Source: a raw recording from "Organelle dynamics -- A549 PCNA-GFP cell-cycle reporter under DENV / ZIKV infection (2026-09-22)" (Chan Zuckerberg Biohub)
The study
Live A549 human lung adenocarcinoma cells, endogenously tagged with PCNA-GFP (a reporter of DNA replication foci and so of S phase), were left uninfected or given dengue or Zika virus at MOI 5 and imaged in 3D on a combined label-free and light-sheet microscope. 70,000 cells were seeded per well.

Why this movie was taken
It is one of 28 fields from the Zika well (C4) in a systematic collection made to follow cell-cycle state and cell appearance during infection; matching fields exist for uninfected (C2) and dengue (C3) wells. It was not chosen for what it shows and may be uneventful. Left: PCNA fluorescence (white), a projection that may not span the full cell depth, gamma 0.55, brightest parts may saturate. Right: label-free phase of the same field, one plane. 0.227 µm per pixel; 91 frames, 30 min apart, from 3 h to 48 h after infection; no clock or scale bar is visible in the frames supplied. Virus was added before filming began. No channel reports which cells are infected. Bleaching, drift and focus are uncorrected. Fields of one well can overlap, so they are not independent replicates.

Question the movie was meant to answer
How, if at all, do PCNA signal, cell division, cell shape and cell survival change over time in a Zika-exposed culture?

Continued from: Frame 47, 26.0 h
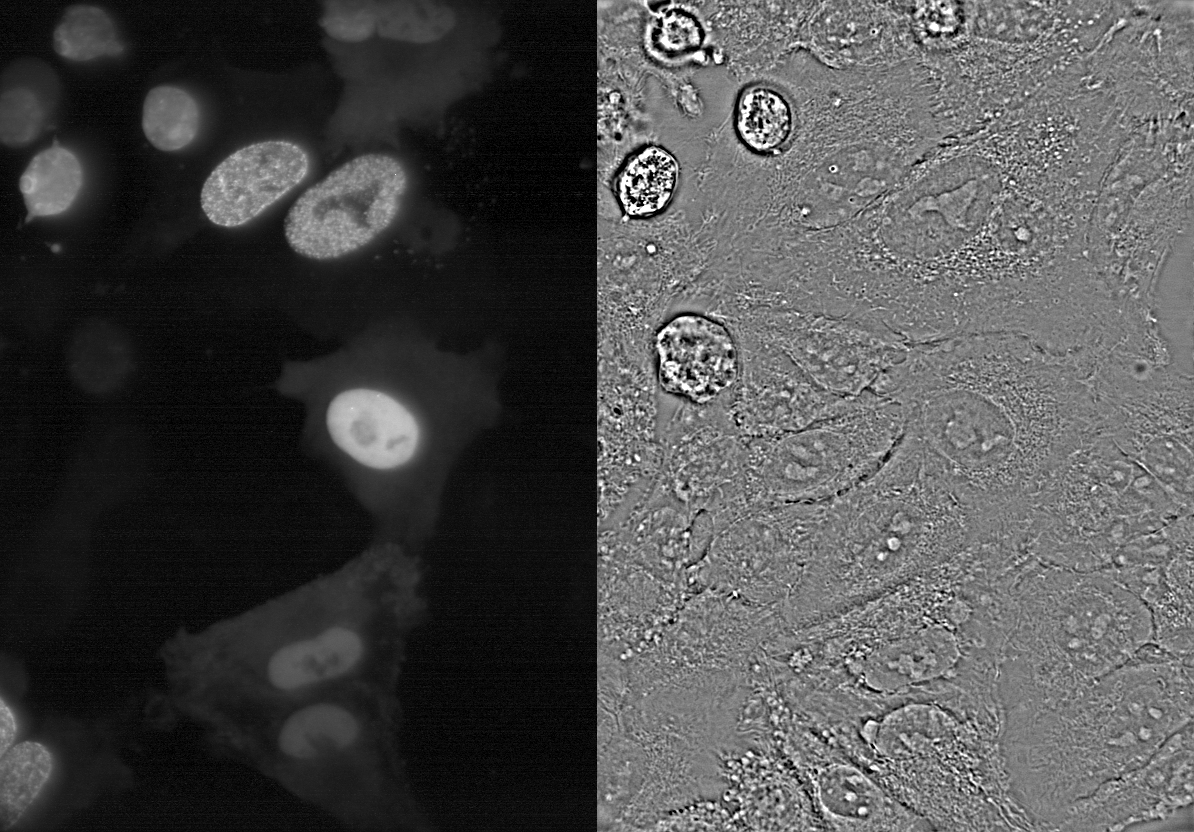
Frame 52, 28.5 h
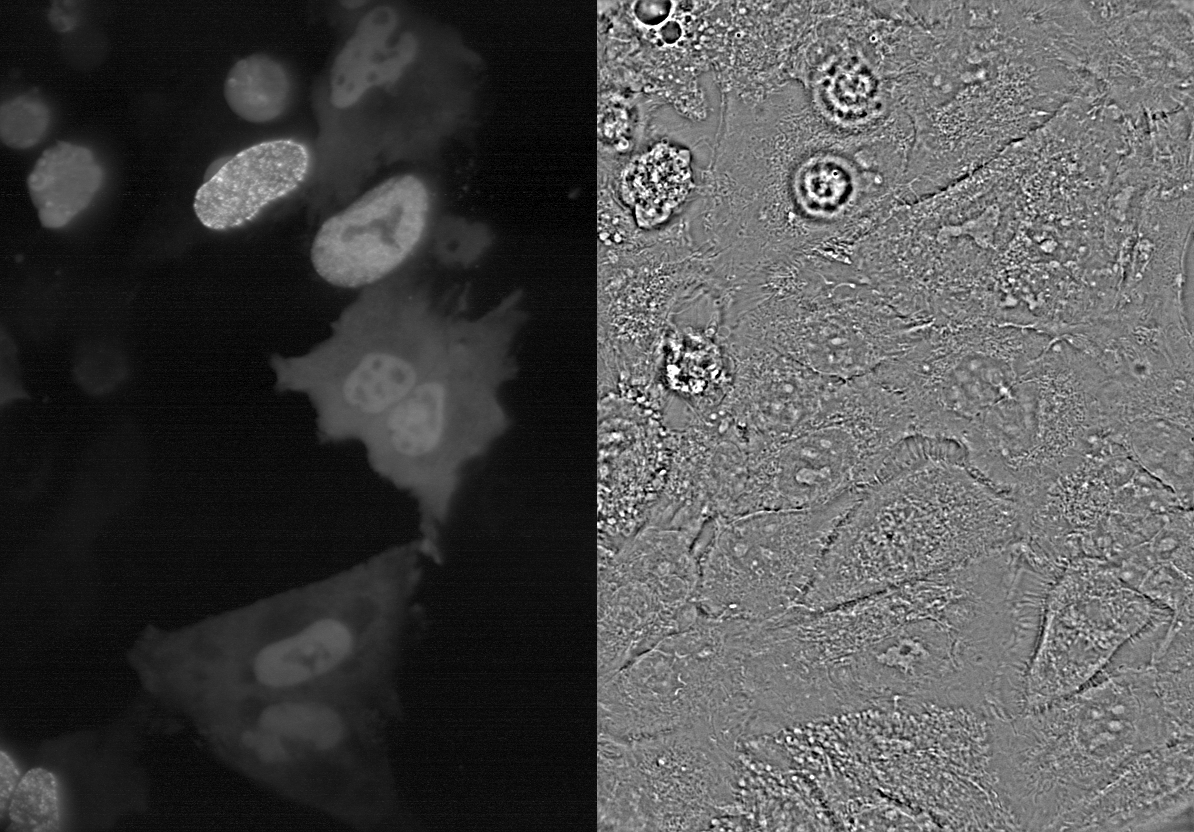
The central cell completes mitosis while its dying neighbours break down. Its nucleus is still intact at 26.5 h; by 27 h the envelope has broken down and PCNA fills a spherical cell, leaving a dark bar where the metaphase chromosomes exclude it. Two daughters are spreading by 27.5 h, and PCNA already marks nuclei with nucleoli at 28 h, quicker re-import than in the first division followed. G2 lasted roughly 2 h.

Among the S-phase cells, one builds sharper foci along its nuclear rim, fitting mid-S. In the large nucleus, which began S at 23 h, the speckles instead fade step by step to less than half their first contrast, without quite reaching its smooth G1 state, as vesicles enlarge beside it. Because its neighbour stays sharp, focus alone is an unlikely cause. Foci also soften between early and mid S in uninfected nuclei, though less than this, so normal progress and slowed replication both remain possible.

None of the rounded upper-left cells recovers. One loses PCNA and leaves clear bubbles, suggesting membrane rupture; another shrinks beside a clear bleb, and a third drifts over an S-phase cell, so it has lost adhesion. This strengthens the death reading, though not its attribution to virus.

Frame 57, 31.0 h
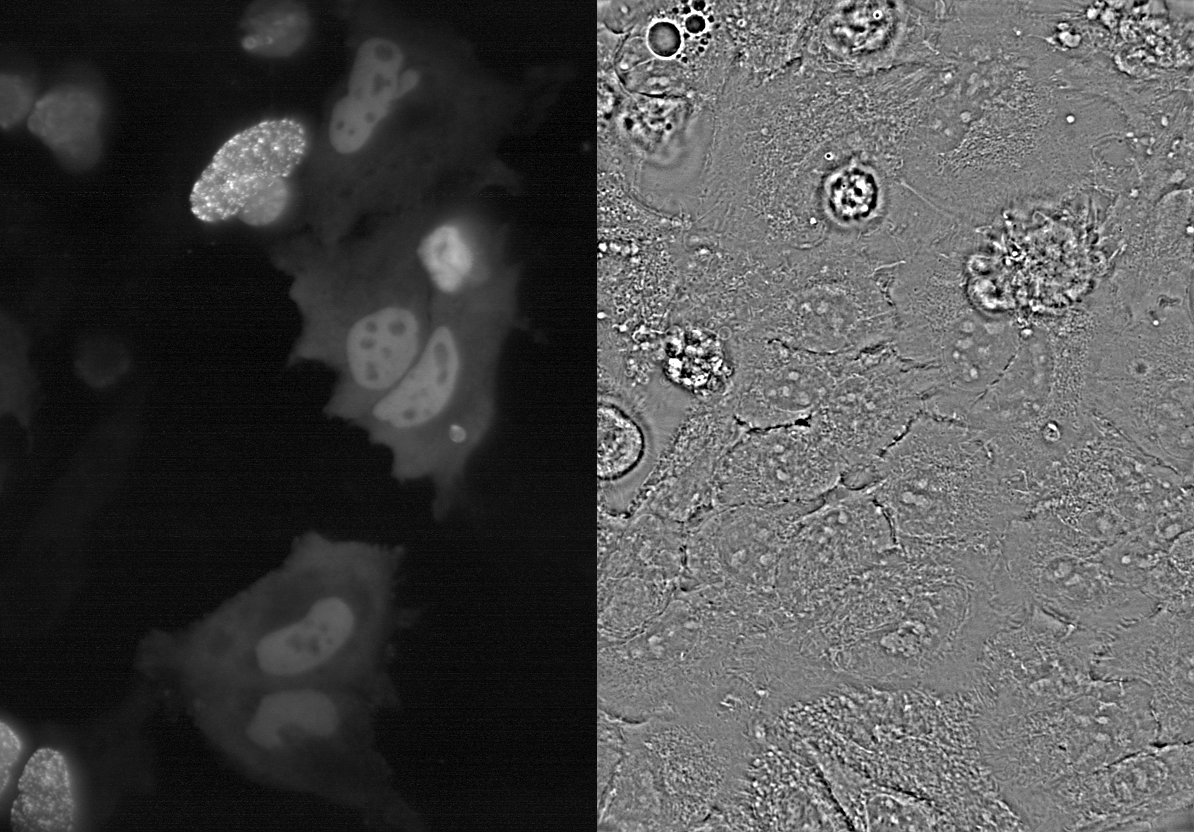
The large-nucleus cell dies, apparently straight from interphase. It pulls in its edges at 29 h with its nucleus still full-sized, then within one frame rounds and blebs as the nucleus collapses to a small, bright body. Mitosis would have released PCNA through the cell; here it stays concentrated, so chromatin condensation during apoptosis fits better. The collapse comes only about 6 h after its first S-phase foci, well short of the 12 h the central cell needed and with no coarse late-S foci seen, so it probably died with its genome part-copied. The fading foci could mean that replication slowed first. Zika stress is plausible but unproven. Another cell at upper right becomes granular and blebbed by 31 h, probably dying too.

PCNA-dim cells still divide: one shows separating chromosome bars at 29 h, another a metaphase-like plate at 30 h, and both sites hold flat cells soon after. A smooth cell at the left edge stays rounded from 30 h, probably in mitosis.

The central daughters enlarge their smooth G1 nuclei, with no foci yet. The upper S-phase nucleus gains coarser, brighter foci, so replication is advancing beneath or beside the detached cell, and the lower-left pair is also still replicating.

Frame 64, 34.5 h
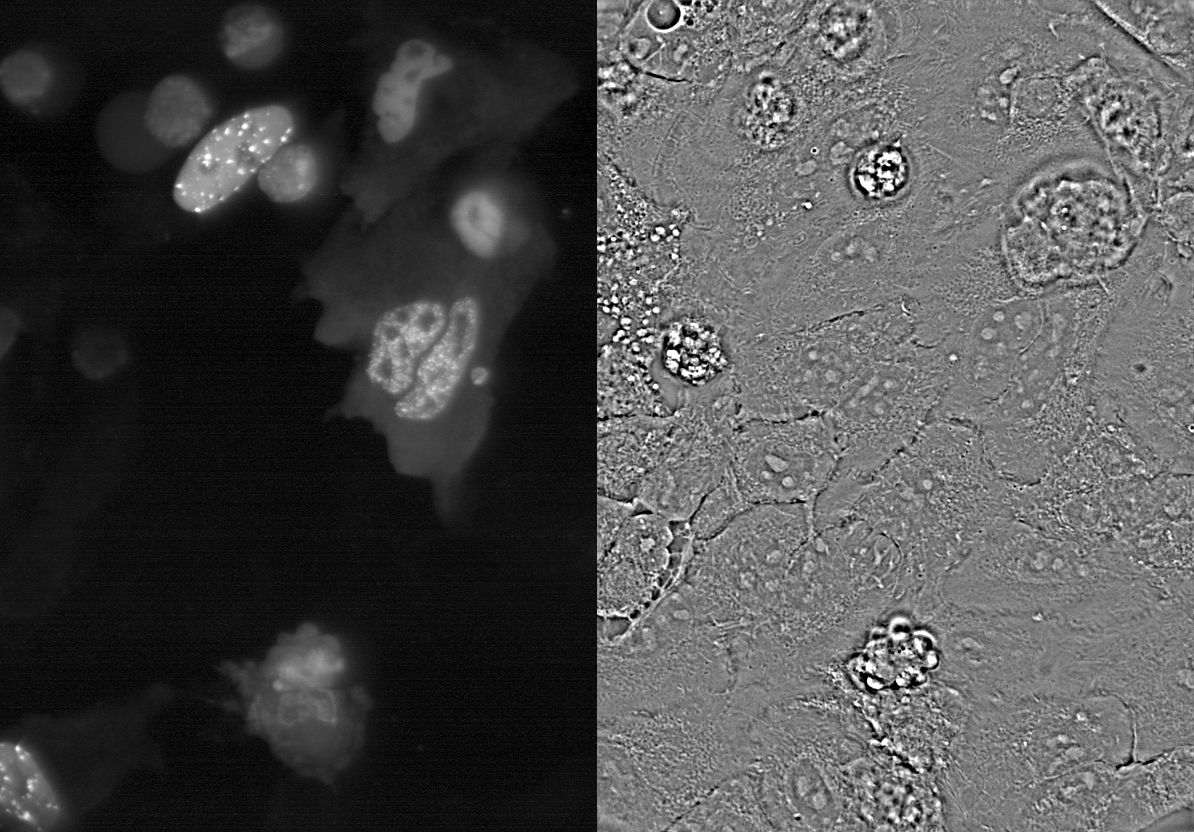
The central sister cells leave G1 and begin copying their DNA while the two sister cells lower down die. PCNA first gathers into speckles in one central nucleus at 33.5 h and in its sister by 34 h, only about 6 h after division. Such close timing fits shared inheritance of cell-cycle regulators, and a G1 this short is not peculiar to the exposed culture: an uninfected pair entered S together about 7 h after birth.

Older S phases are finishing. The upper nucleus gathers PCNA into coarser clumps, then by 34.5 h keeps only scattered foci in a smooth nucleoplasm, as clamps unload. The lower-left pair also reaches large late-S foci. As these nuclei began between 18.5 and 19.5 h, S has lasted about 15 to 16 h, longer than the central cell's but close to the 14 to 15 h of uninfected nuclei, so it is no sign of a replication block.

The upper lower-sister retracts at 31.5 h, leaving spiky retraction fibres, then blebs; the other collapses from 33 h. Their separate collapse argues against the failed cytokinesis suggested earlier. Neither visibly entered S after dividing, so apoptosis from a long G1 is likely. A neighbouring PCNA-dim cell also becomes rounded and granular. Clustered death suits spreading Zika damage, still unproven.

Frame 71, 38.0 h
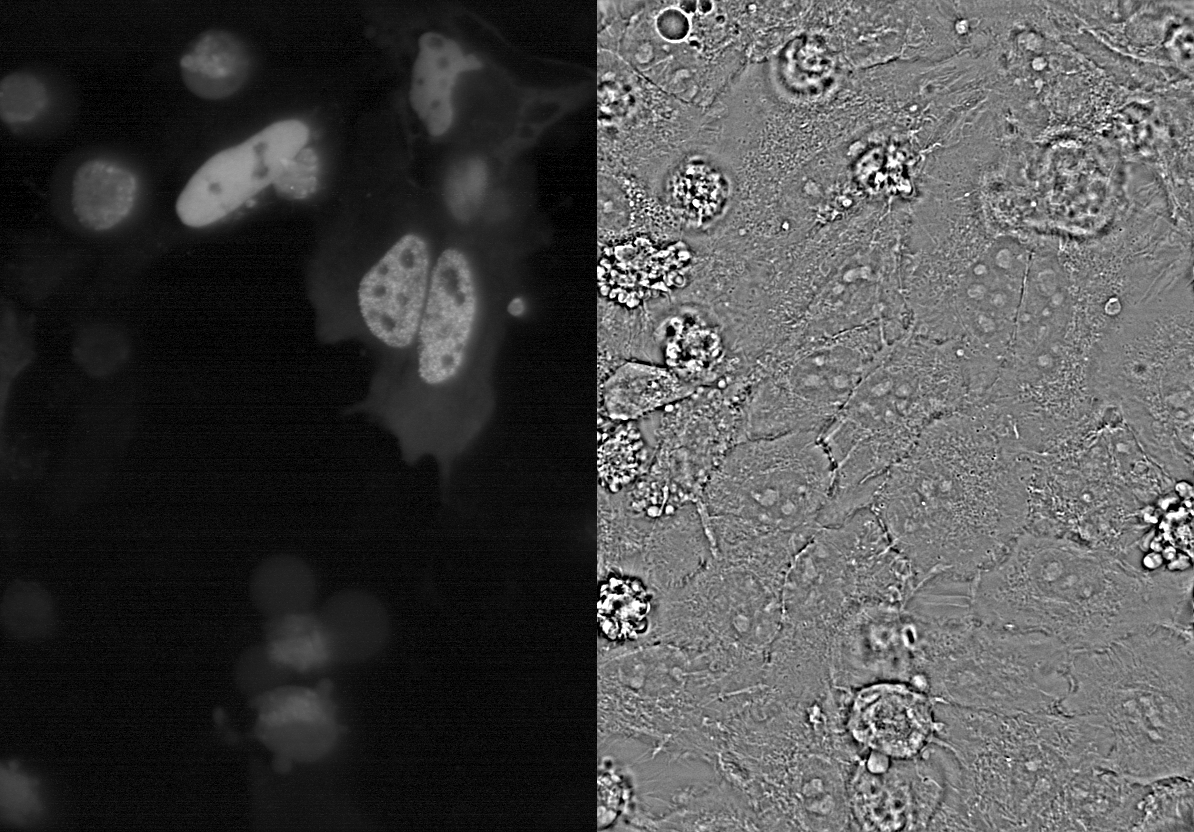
Replication finishes in the older S-phase cells, and one of them enters mitosis, as death spreads around them. The upper nucleus unloads its last PCNA foci by 35 h and stays smooth, fitting G2; three hours without mitosis is still within the range seen here. The visible lower-left nucleus is also smooth by 35 h. At 37 h its PCNA spreads through the whole cell, as when the nuclear envelope breaks down, at 37.5 h the cell is a sphere on retraction fibres, and by 38 h it is blebbed at the field's edge. That sequence is mitosis rather than death, after a G2 of about 2 h.

The central sisters keep replicating: their nuclei fill out, and finer, more even PCNA speckles replace the uneven texture. A clear phase boundary supports two separate cells.

The lower dying cells advance towards rupture. One has pale, PCNA-containing balloons by 37 h, and the other rounds completely. The large-nucleus cell's condensed remnant fades by 38 h, probably leaking PCNA. Among PCNA-dim cells, the vesicle-packed area at the left edge gives way to heavily blebbed cells, and another appears at the right edge. Apoptosis is likely, although normal mitoses also bleb here; late Zika cytotoxicity is plausible but unproven.

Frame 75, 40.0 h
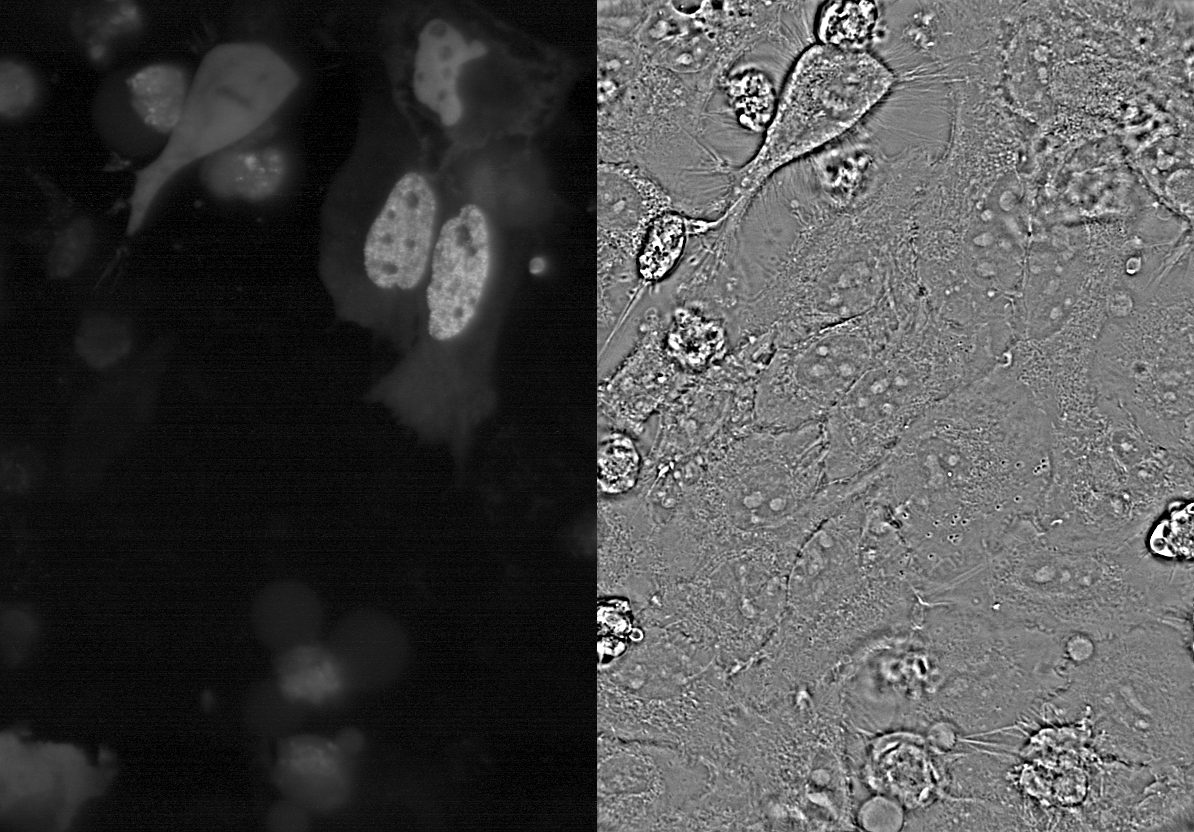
The upper G2 cell enters mitosis even with dying cells against it. Its nucleus is intact at 38.5 h; at 39 h PCNA leaks into the cytoplasm as the envelope starts to fail, and by 39.5 h it fills the cell. A thin dark bar at 40 h probably marks condensed chromosomes excluding PCNA. G2 thus lasted about 4 h, twice that of the lower-left cell. The cell has pulled in its edges over retraction fibres but stays teardrop-shaped, so rounding is incomplete; no division is visible yet.

The lower-left mitotic cell flattens by 38.5 h with PCNA throughout, as in earlier daughters, so it has left mitosis; its sister, if there is one, lies beyond the field. A blebbed left-edge cell also extends processes, so the apoptosis reading there was too confident, although it remains compact and granular.

The central sisters are still replicating after 6 h. Death continues elsewhere: the right-edge cell swaps many blebs for clear balloons. A new PCNA-dim cell rounds at lower right by 39.5 h, either dividing or dying.

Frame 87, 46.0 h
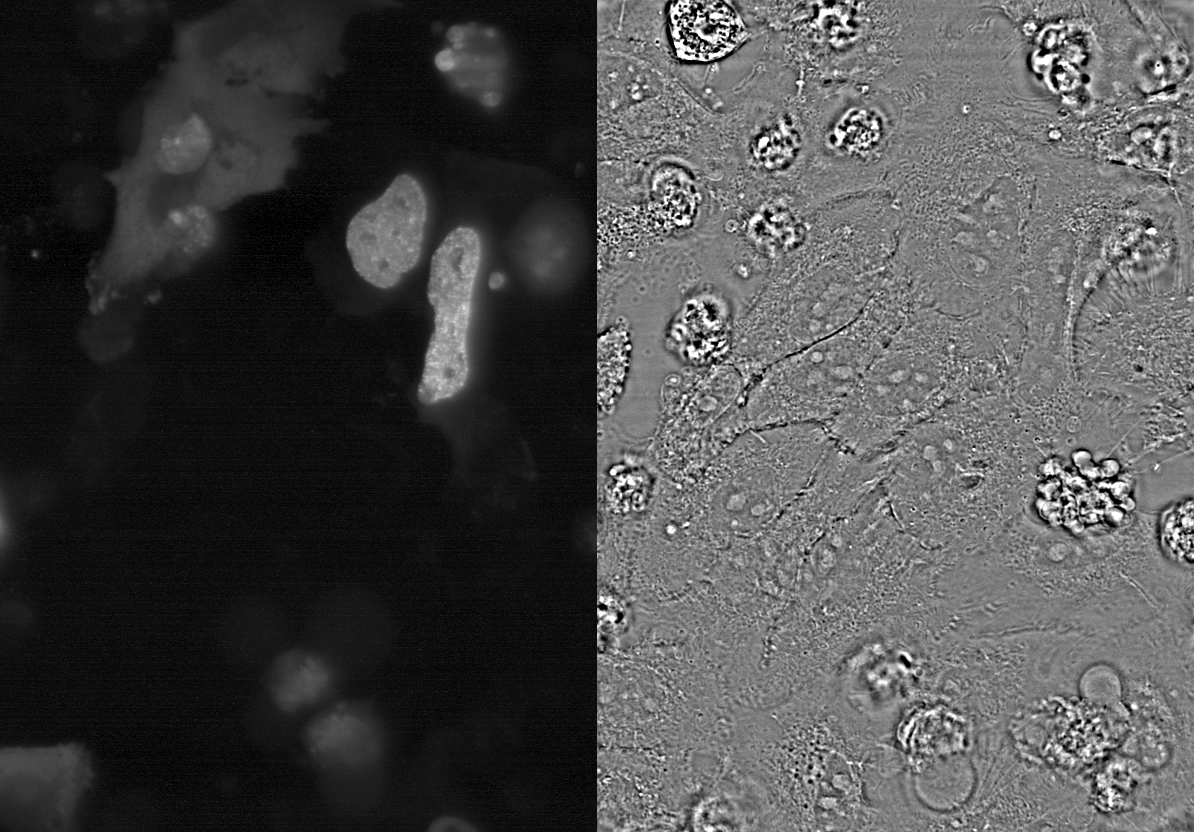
Division and death now run side by side. The upper mitotic cell keeps a dark chromosome bar to 41 h, and by 41.5 h PCNA fills two separate spreading regions, so it divided. With the envelope failing at 39 h, its mitosis took about 2 h, against an hour or less for the central cell, and it never fully rounded; crowding by dead cells or late stress could both delay it. Even at 46 h PCNA is still spread through the cytoplasm with no bright nucleus, so re-import is slow, slower than after the first division followed.

Above the central sisters, a cell born in the top-edge division at about 25 h dies after some 17 h without entering S. Its nucleus is smooth and indented at 41.5 h; at 42 h its PCNA breaks into balloons, then contracts into a compact remnant. The PCNA-dim cell that rounded at 39.5 h becomes two granular bodies by 41 h, but neither respreads and a clear balloon persists, so death, perhaps after division, is likely. Another cell at right is densely blebbed at 46 h.

The central sisters have replicated for about 12 h. One's speckles soften, perhaps nearing S-phase exit; the other stays speckled as its nucleus lengthens and becomes notched, from crowding or perhaps cytoplasmic virus factories. Infection remains unproven.

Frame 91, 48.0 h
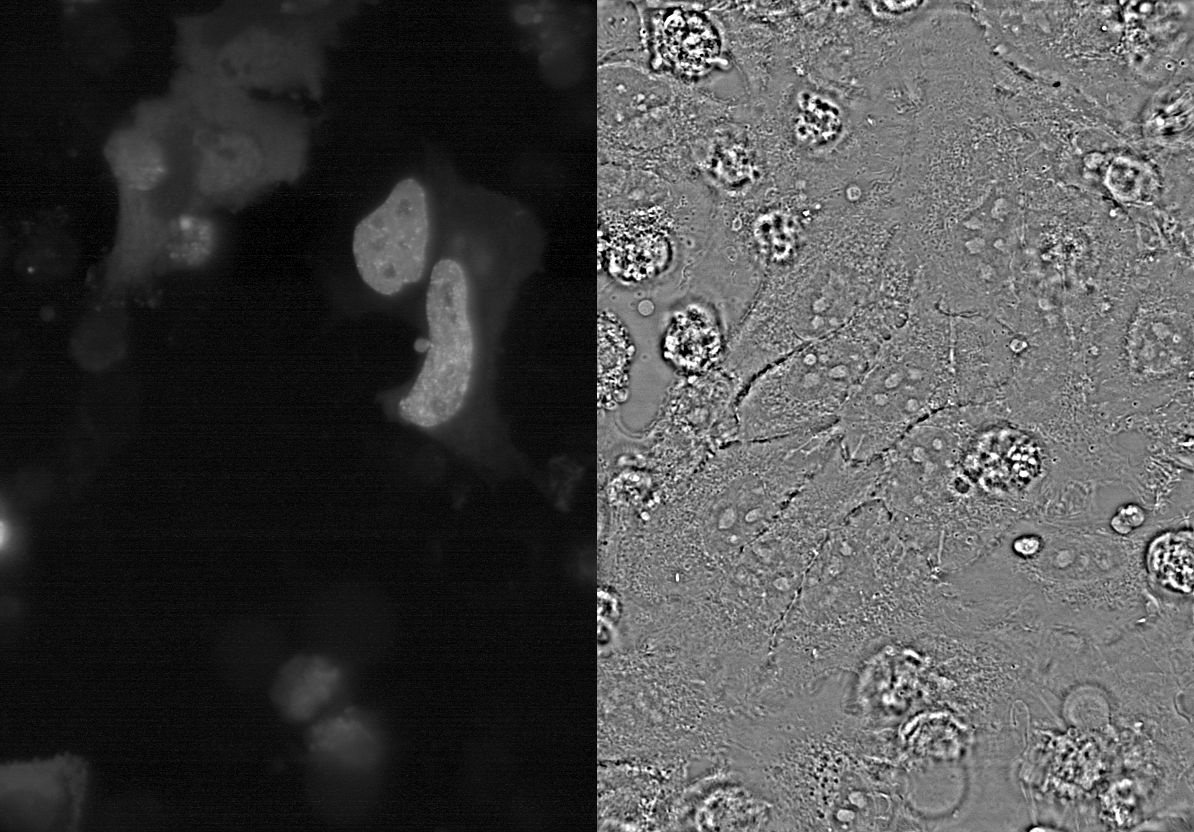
The central sister cells are still replicating, now about 14 h into S phase, a length uninfected cells also reach. In one, the nucleoplasm is smoother with scattered PCNA foci, fitting late S. The longer, bent nucleus stays speckled, but from 47 h its PCNA dims, by about a quarter at 48 h, while its cytoplasm brightens by about half. Because the nucleus and foci persist, mitosis is unlikely; leakage through a strained nuclear envelope would fit, but so would the cell changing thickness as it spreads beside a dying cell lying on it. The small round PCNA-positive body at its edge at 48 h is not a nuclear bud: it lay on the other side of the nucleus at 46.5 h and passed across it, so it is probably a fragment shed by a dead cell.

The cell that divided at about 41.5 h now shows two dim nuclei with nucleoli and a cleft between the cell bodies. This favours completed division over slippage, although after 6.5 h little PCNA has been re-imported.

The densely blebbed cell at right sheds round bodies by 47 to 47.5 h and shifts over its neighbours, fitting apoptosis. Division and replication thus continued late in the film as deaths accumulated. Uninfected fields filmed alike hold few dying cells at 48 h, so exposure to Zika is the likely cause, although no marker shows which cells are infected.

